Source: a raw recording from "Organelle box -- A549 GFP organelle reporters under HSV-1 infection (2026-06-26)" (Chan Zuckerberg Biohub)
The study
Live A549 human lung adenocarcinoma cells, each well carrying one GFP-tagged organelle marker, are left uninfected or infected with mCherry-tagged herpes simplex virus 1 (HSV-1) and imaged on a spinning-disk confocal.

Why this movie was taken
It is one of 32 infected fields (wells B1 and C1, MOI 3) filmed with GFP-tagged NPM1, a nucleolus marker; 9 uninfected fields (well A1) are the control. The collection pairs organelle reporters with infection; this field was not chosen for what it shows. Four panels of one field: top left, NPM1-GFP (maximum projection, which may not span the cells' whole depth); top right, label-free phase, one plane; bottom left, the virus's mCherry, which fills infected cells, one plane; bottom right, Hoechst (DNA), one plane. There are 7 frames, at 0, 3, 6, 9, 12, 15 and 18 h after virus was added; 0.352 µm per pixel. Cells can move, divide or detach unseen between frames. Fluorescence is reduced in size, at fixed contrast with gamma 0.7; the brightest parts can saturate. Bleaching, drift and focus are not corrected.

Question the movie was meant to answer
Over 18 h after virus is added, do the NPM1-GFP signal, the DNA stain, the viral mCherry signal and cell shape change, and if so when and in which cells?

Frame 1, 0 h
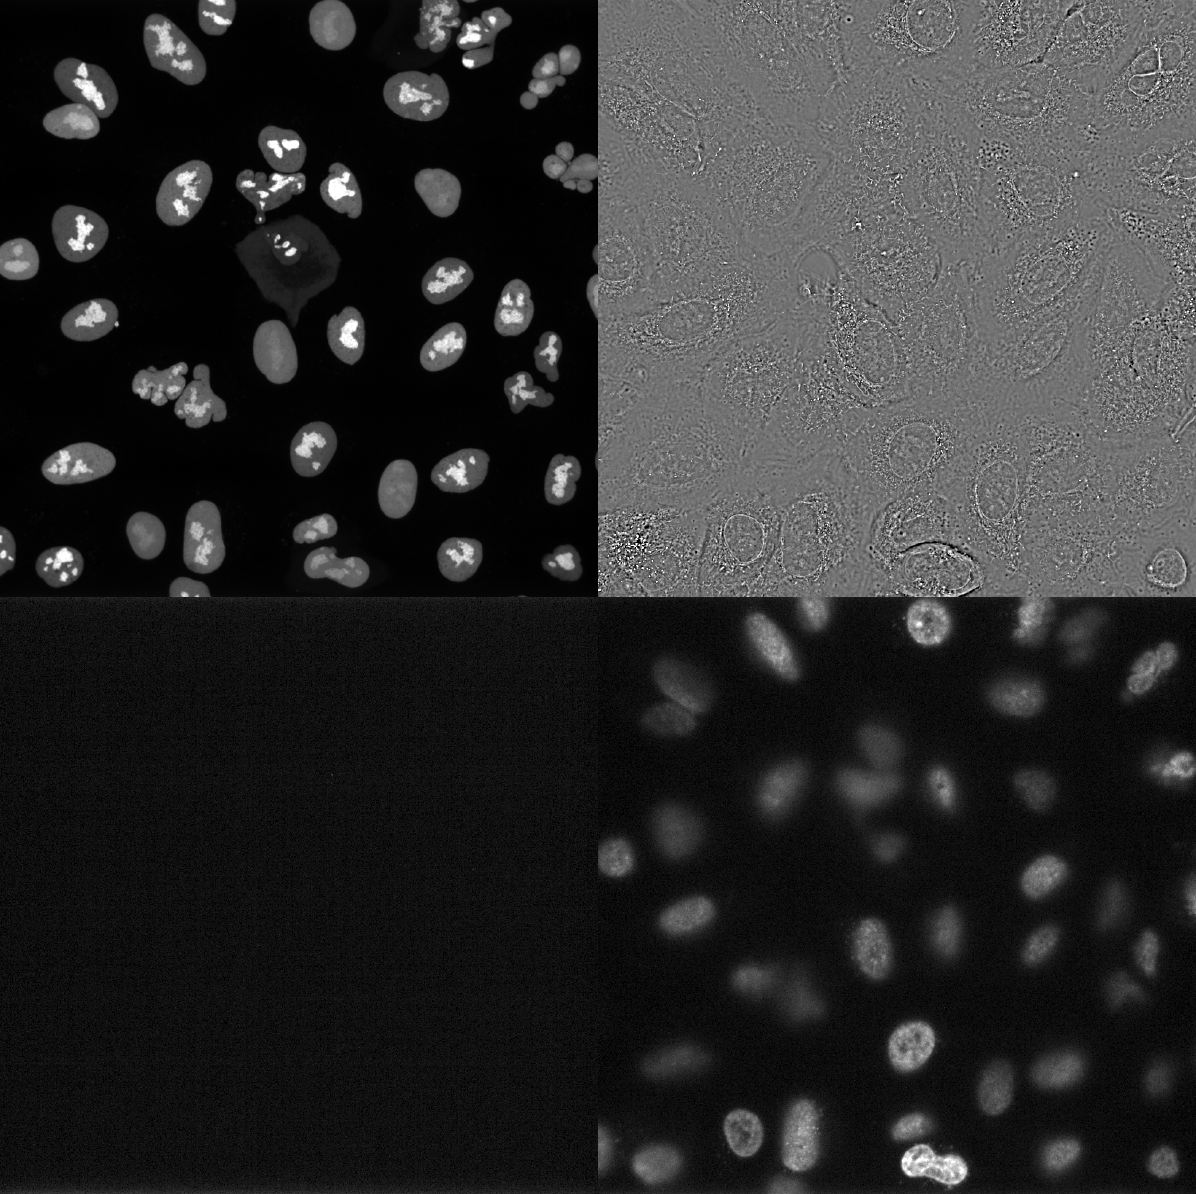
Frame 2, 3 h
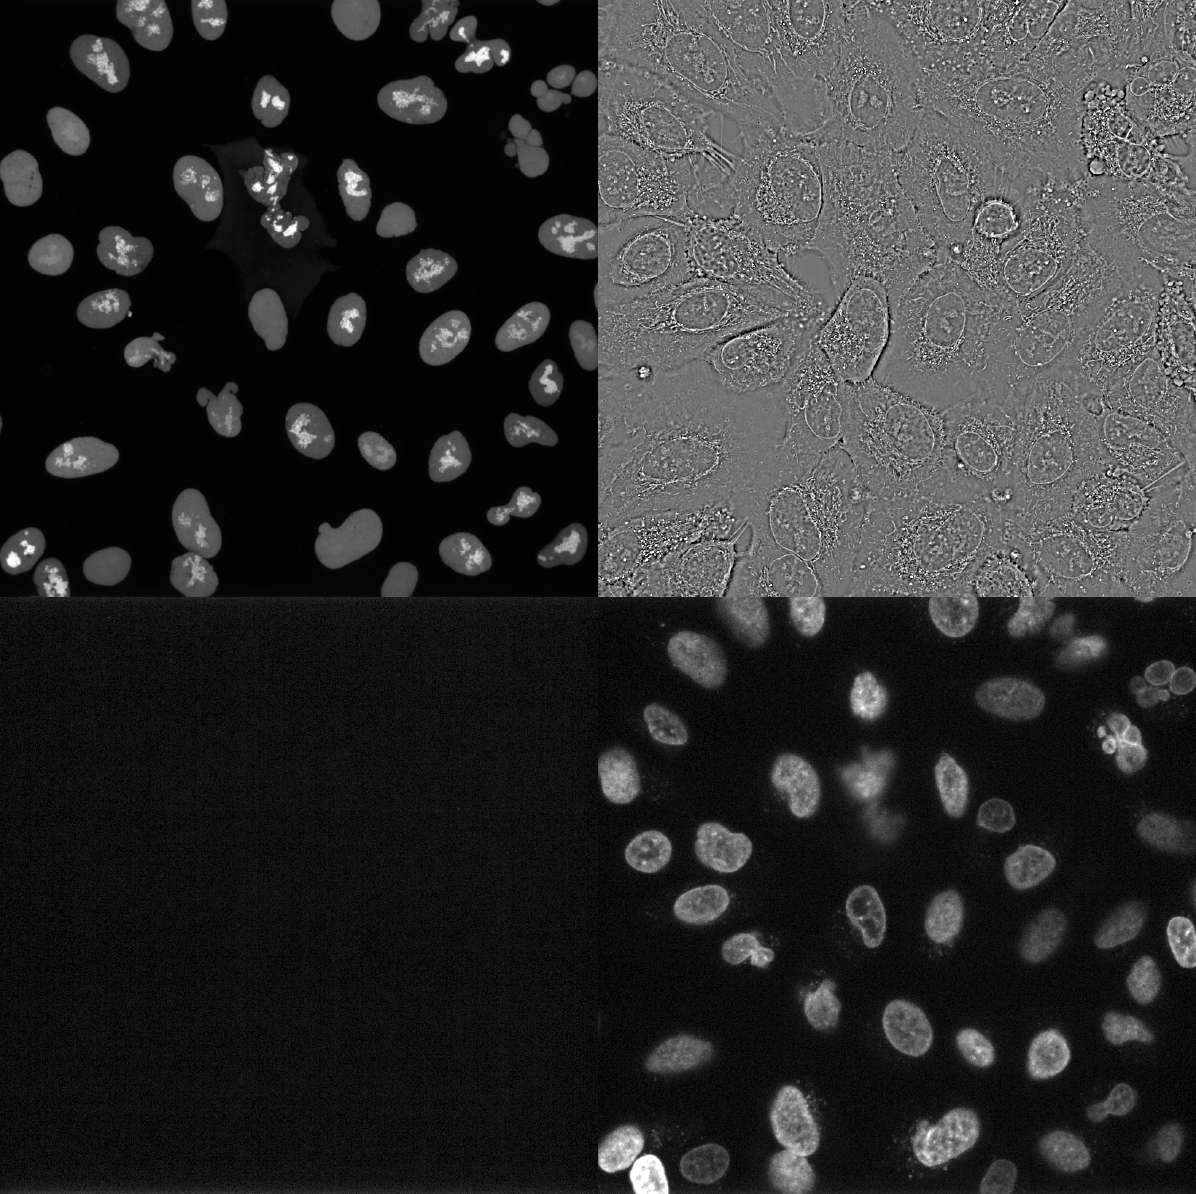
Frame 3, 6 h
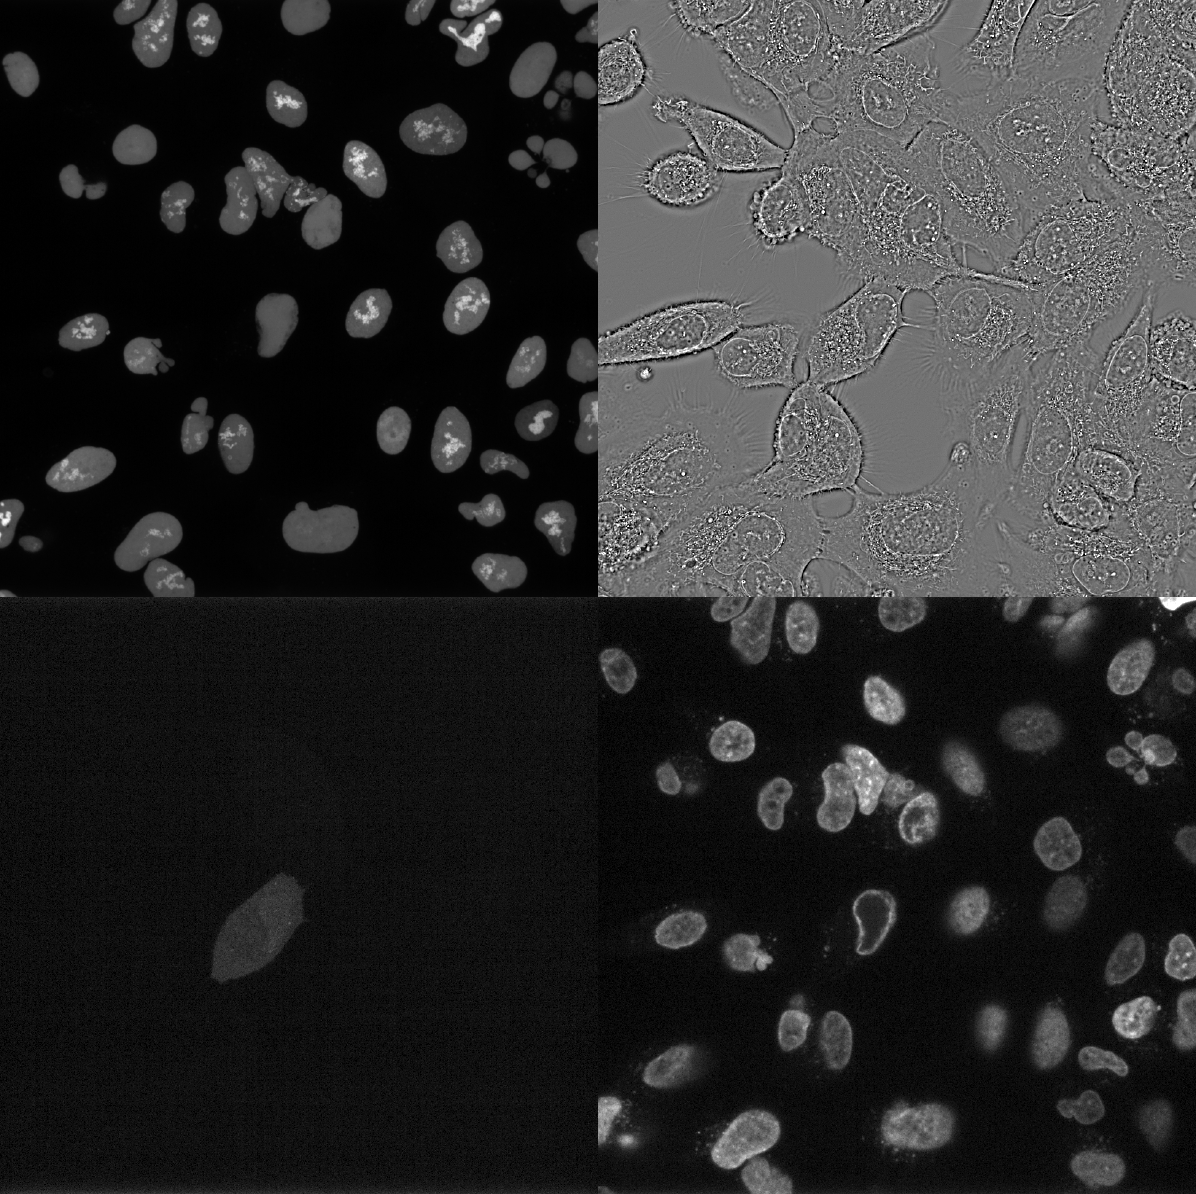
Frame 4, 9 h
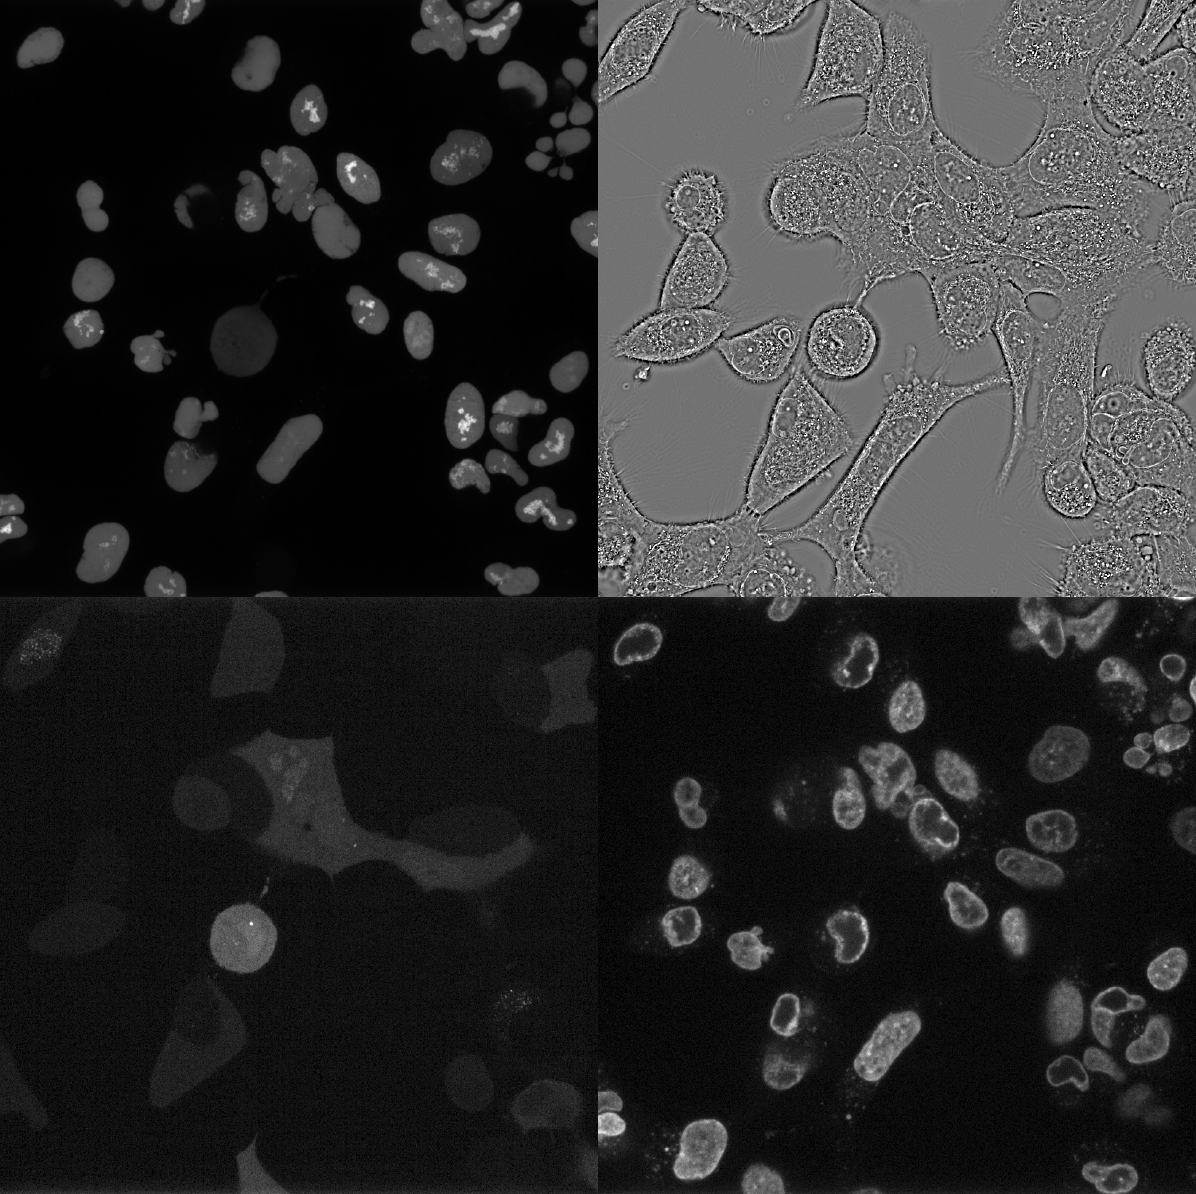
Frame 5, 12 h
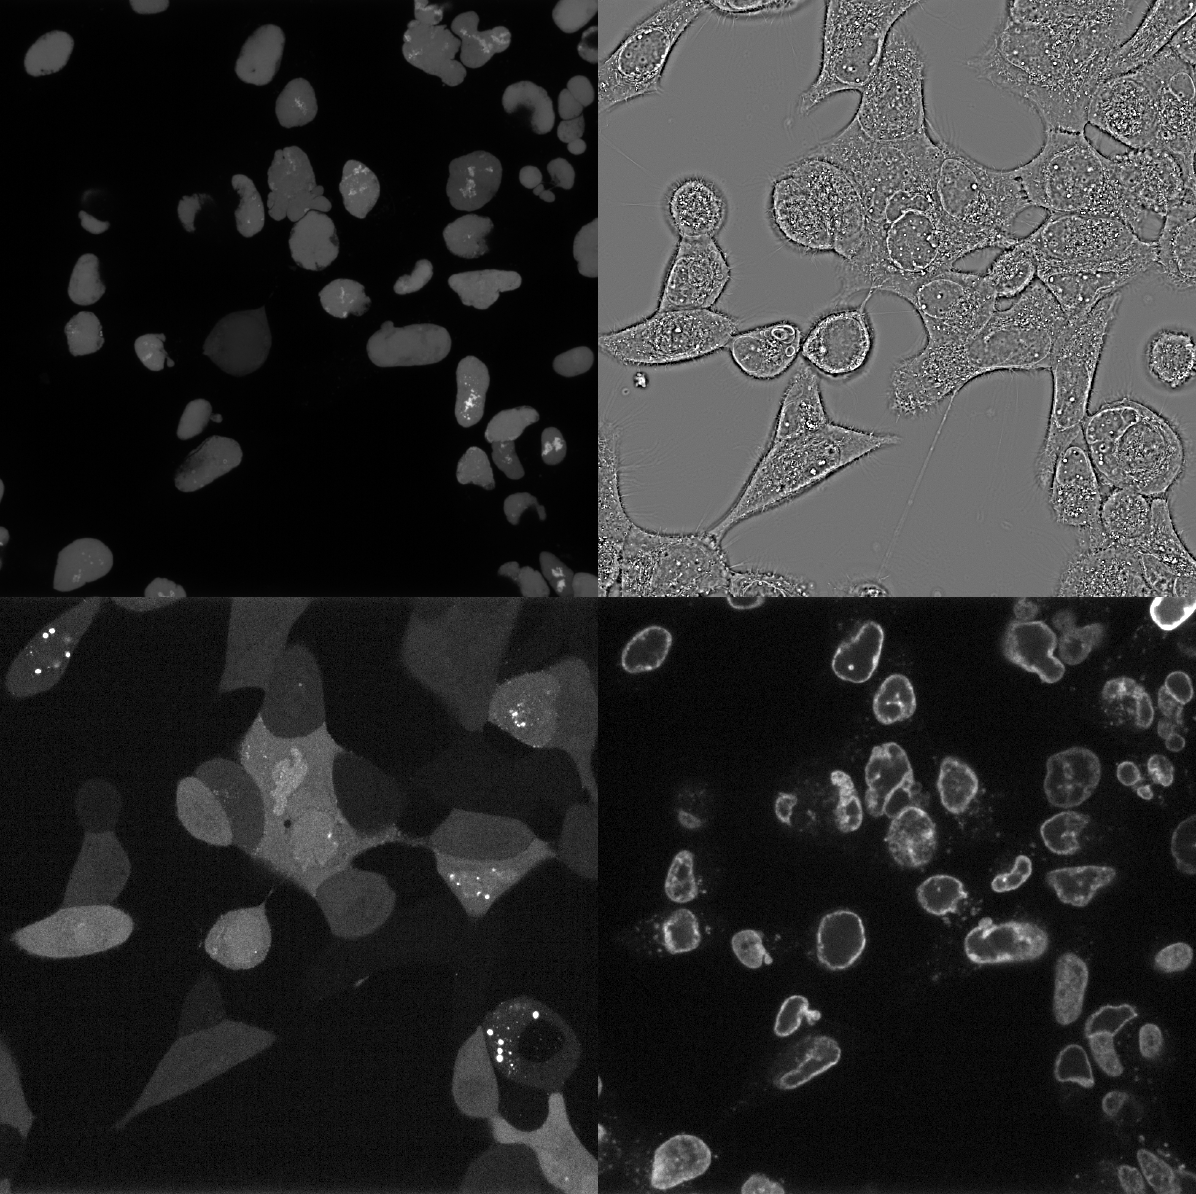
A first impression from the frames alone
Nucleoli become lacy within 3 h, before any reporter. Seen: compact NPM1 masses become granular and lower in contrast in many nuclei; earlier notes report compact nucleoli retained in the uninfected fields and loosening in two other infected fields. Known: HSV-1 immediate-early expression begins within hours, and viral proteins later alter nucleoli. Inference: the breadth of the change in a sheet that later turns mCherry-positive at widely different times suggests a step common to most cells, such as virion components, immediate-early proteins or soluble inoculum factors, and not the stage of replication. The looser form resembles the partial unravelling seen when ribosomal RNA transcription is disturbed.

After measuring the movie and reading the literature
Nucleoli fray early, before the virus reporter shows
Within three hours of adding herpes simplex virus, the nucleoli (ribosome factories) of most measured cells (68 of 76) become more ragged and lacy, while the virus's red reporter is still undetectable and uninfected cells show no such overall shift (22 of 57).

What is untested comes first. There is no mock-inoculum well, no inactivated virus, no drug arm and no viral-protein stain, so cause and mechanism are inference. What follows as seen is shape.

Nucleoli of growing A549 cells are solid, lobed masses of NPM1. By 3 h after virus, many have become thin, granular networks, dimmer against the nucleoplasm (checks for two other infected fields). Uninfected nuclei mostly keep smooth masses.

In linked nuclei the NPM1 outline became more ragged in 68 of 76 infected pairs against 22 of 57 uninfected; clearly so in 53 against 5. Infected medians went from 0.302 to 0.410, controls 0.277 to 0.281. Only 41 of 76 passed the controls' 95th percentile, so this is most cells, not all. Control fields stayed flat through 18 h, while infected fields reached 0.45-0.50 by 6 h, and many nuclei then lost nucleolar NPM1.

Could the imaging make it? Capping bright pixels or blurring leaves a rise; fading plus noise gives at most 0.310, and nuclei of stable area rise in 41 of 44. A maximum projection can overlay or omit structure, but the controls were projected alike; a change of nuclear thickness was not measured. Results against: among nuclei brightest in contrast at 3 h only 5 of 10 infected rose, and one stratum did not separate. Contrast alone drifts in controls.

At 3 h, 0 of 124 infected-field nuclei exceeded 7 red units, with controls up to 6.1; later values reach hundreds. A dark reporter does not mean uninfected: at this dose about 95% should receive virus, and a tagged immediate-early protein was seen by 2-3 h elsewhere.

The first reader's early common step is reasonable. Its claim that replication stage does not matter is unsupported: loosening did not predict onset in 21 cells, a weak test. Its rRNA analogy needs care: a polymerase I inhibitor concentrates NPM1-GFP, while CDK inhibition disperses it. HSV-1's ICP22 targets CDK9, a candidate, yet the drug's round globules and raised nucleoplasmic pool were not found here.

NPM1 (B23) dispersal by HSV-1 is known and involves UL24. The nearest opened paper found B23 not markedly affected until 8-14 h. What remains new is an earlier fraying, seen live in two wells. Two key papers were not readable, so priority is uncertain.

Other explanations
Probabilities here and for the main explanation are for the initiating cause and sum to about 100%.
1. Incoming virion components before new viral expression (about 15%): FOR breadth and speed. Untested: no inactivated-virus or cycloheximide arm.
2. Inoculum or handling effect not given to well A1 (about 12%): FOR one control well, mock handling unrecorded. AGAINST it progresses through 9 h in two wells; a handling shock would be expected to recover (inference).
3. Host RNA polymerase I shutdown alone (about 4%): AGAINST drug inhibition concentrates NPM1.
4. Focus, bleaching, saturation, noise, projection or display (under 4%): tests in checks speak against it as the main cause.
Within the main explanation: UL24-driven B23 dispersal occurring earlier than recognised. FOR UL24 is involved and sufficient alone. AGAINST the published B23 change is later.

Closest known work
Nearest opened: PMC2885023 (opened): HSV-1, MOI 5, HeLa, fixed; says B23.1 'is not markedly affected until after 8-14 h', and B23 still delineates nucleoli at 7 h. Same virus and protein; differs in cell, tag, live imaging. New here: shape change at 3 h, not full dispersal; the two may be compatible, since lacy B23 could still delineate a nucleolus.
PMC3019417 (opened): UL24 is involved in and sufficient for B23 redistribution; no early lacy phase or time course given.
Calle 2008, PMC2346767 (tried, not in the open collection; known only as cited): B23 throughout nucleus by 14 h.
Lymberopoulos 2011 Virology (cited in a check, not opened): UL24 and B23 dispersal; could hold earlier times.
PMC10723795 (opened): NPM1-GFP and nucleolin under CDK inhibitors; similar but not identical form, no virus.
PMC11494995 (opened) and PMC8473234 (opened): ICP22 targets CDK9; host transcription reduced by 3 h; passages read have no nucleolar imaging.
PMC7948757 (opened): ICP0 at 2-3 h, MOI 3; passages found do not describe nucleoli.
PMC10374626 (opened): nucleoli segmented by nucleolin; passages found report no early loosening.
PMC5722503 (opened): Pol I inhibition lowers HSV-1 ICP0; passages read do not show HSV-1 nucleolar shape.
PMC10535440 (opened): UL24 redistributes B23; no early time found.
PMC5051704 (opened): actinomycin D caps; no early HSV-1 nucleolar fraying in passages found.

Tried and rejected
Fixed-threshold area and contrast alone: contrast drifts in control A8 and is variable in A0 (4.5 to 2.4, 0 to 3 h), so a half-height shape measure was used.
Predicting reporter onset from 3 h loosening: no relation, n=21, inconclusive; most tracks break.
Within-frame contrast versus mCherry: negative in B13 at 9 and 12 h (rho -0.44, -0.45); not significant in the other seven comparisons.
Fragment count: only 2.3 to 2.7 in infected, 2.3 to 2.2 in controls, so fraying more than splitting.
Saturation, blur, fade, added noise, area change and long links: none accounts for the rise. Blur does shrink it (0.275 to 0.313). Raggedness rise tends to go with area loss (rho -0.21, p=0.06).

